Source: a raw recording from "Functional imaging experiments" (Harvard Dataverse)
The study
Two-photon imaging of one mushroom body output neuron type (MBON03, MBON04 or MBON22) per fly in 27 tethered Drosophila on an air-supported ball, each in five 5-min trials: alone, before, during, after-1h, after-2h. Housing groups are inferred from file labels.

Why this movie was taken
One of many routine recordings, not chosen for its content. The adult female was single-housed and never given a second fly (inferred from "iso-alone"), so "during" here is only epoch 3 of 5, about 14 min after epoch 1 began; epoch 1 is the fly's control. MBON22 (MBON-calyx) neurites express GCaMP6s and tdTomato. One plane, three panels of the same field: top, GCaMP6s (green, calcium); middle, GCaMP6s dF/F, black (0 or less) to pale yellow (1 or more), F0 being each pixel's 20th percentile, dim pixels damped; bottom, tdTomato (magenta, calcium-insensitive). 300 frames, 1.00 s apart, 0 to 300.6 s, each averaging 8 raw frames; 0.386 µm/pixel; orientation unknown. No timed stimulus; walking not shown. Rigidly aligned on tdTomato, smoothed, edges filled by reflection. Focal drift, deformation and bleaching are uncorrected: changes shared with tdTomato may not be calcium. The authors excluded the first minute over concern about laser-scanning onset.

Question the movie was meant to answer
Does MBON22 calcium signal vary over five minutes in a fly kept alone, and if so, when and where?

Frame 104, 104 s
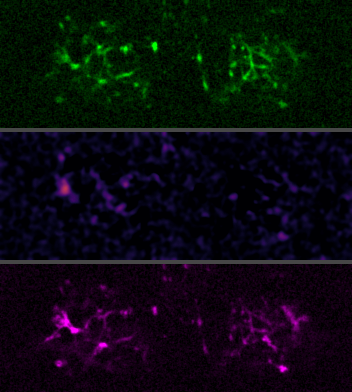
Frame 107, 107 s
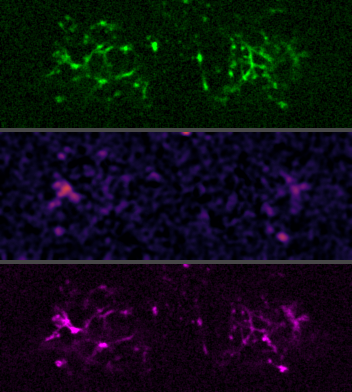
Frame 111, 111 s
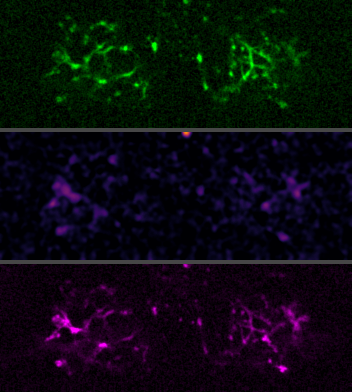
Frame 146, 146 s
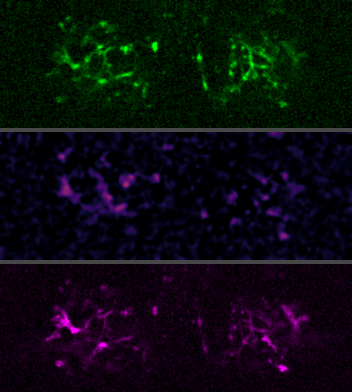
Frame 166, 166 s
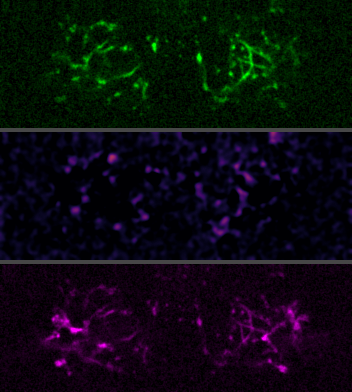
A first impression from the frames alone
Lateral calcium rises and falls together in the two arbors over seconds to tens of seconds. Both lateral sets are raised at 112, 137, 214, 223 and 291 s and low at 163, 206, 240 to 273 and 301 s, while lateral tdTomato stays nearly steady. My earlier measurement after the first minute gave a left-right correlation of about 0.97 for lateral GCaMP6s and 0.09 for tdTomato. Such synchrony without a stimulus suggests one neuron feeding both sides, shared input, or a brain-wide state such as walking. In a fly kept alone it also sets how much change can arise without a social partner.

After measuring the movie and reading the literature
Outer branches brighten together on both brain sides
In one fly kept alone, calcium in the outer nerve branches on the left and right rose and fell together in all five recordings, possibly because the same neurons send branches to both sides, which was not tested.

What is not tested comes first: one fly, no second animal, no walking trace, no one-sided label. The cause of the synchrony and of the bout timing is inference.

The observation holds. In main, 5 of 5 left and 5 of 5 right rises after 66 s have a partner within 3 s; over five recordings of this fly it is 15 of 17 and 15 of 18, with no tdTomato rise above the same threshold at any of the 35. Five rises were unmatched, and epoch 5 had none on either side. GCaMP correlates across the midline at 0.95 and tdTomato at about -0.25. The reader's tdTomato value of 0.09 is not reproduced; the contrast is.

Artefact is unlikely in main. After regressing tdTomato, background and registration measures the correlation is 0.963, against null maxima of 0.44 and 0.28, and 0.91-0.97 in the other four epochs. A weaker regression gave 0.81, and 0.58 after high-pass filtering. Cleaned tdTomato is itself correlated in epoch 5 (0.54), so that epoch is weaker evidence. Averaging hides lags below a second but should not separate the two channels in this way.

The synchrony is less surprising than it looks. Published single-cell anatomy gives MBON22 terminals on both sides in the crepine, so each arbor may hold branches of both cells. The 70 um arbor spacing fits that, but the plane was not identified and shared input to two cells would look the same.

Bout timing may follow movement. A lateral rise accompanied 12 of 19 abrupt background steps, more than under time shifts (p 0.0002). The test was post hoc, seven steps had no such rise, single-movie p values ran from 0.01 to 0.15, small effects also appeared in the medial region and in tdTomato, and a motion proxy failed. Bilateral and walking-related activity are already published for other cells.

The residue of interest is that there appear to be two signals. In all five recordings two mirror-symmetric components stand well above the rest (30% and 9% in main, next 1.4%), matching low- and high-ratio branches, although one left spot is mixed and the two time courses are partly correlated (0.21-0.48). Two cell types or two compartments would both fit; driver expression in single cells would decide. The source paper was not found. For this fly, lateral signal varies by 13-14% of its mean while alone in epoch 3, and 6-18% across epochs.

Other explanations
1. Two unilateral cells with common input: about 0.3. Same traces expected at 1 s; not separable here.
2. The lateral signal comes from a second bilateral cell type in the driver (about 0.4) or a distinct compartment; compatible with the main explanation. For: lateral spots have GCaMP/tdTomato 0.36-0.72 against 2.0-3.2 near the midline in 5 of 5 movies, and two mirror-symmetric components dominate. Against: one 'L spot' is mixed (lateral 0.73-0.81, medial 0.37-0.54, ratio 0.74-1.00), lateral and medial traces still correlate at 0.21-0.48, and PCA axes need not be cell types. Driver expression was not available.
3. Motion, focus or bleaching: about 0.03 as the cause in main, where cleaned tdTomato correlates 0.07; somewhat less secure in epoch 5.
4. Background or laser power: about 0.02. Background subtraction leaves r at 0.954; medial cleaned variation is 3-4% against 13-14% lateral.
5. Walking specifically, not grooming or arousal: cannot be told.

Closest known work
Nearest: PMC4273437 (Aso 2014, passages opened): same neuron, bilateral crepine terminals; anatomy, no calcium recording in those passages. Left as new: a single-fly recording consistent with that anatomy.
PMC10495430 (passages opened): most neurons correlate with running or flailing over seconds to a minute; many small clusters are bilaterally symmetric. Same kind of co-fluctuation; MBON22 not named in passages read.
PMC10168698 (passages opened): activity follows spontaneous walking bouts; MBON22 not named there.
PMC12889419 (passages opened): larval MBONs range from lateralised to symmetric under unilateral odour; stimulus-driven.
PMC7909955 and PMC10945696: passages opened; nothing found on MBON22 activity.

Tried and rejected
Stray light, laser gain, registration shift and clipped tdTomato (3.8% and 0.02% of lateral pixel-frames) as causes of synchrony in main. Image processing: frame averaging cannot create opposite behaviour of GCaMP and tdTomato, spatial smoothing does not span 70 um, and alignment used tdTomato; this is reasoning, as raw frames were not available. The averaging does hide lags under 1 s, and a single plane cannot show where the cells project. A motion proxy failed; the behaviour movie could not be opened; one paper id was an unrelated article, not used.

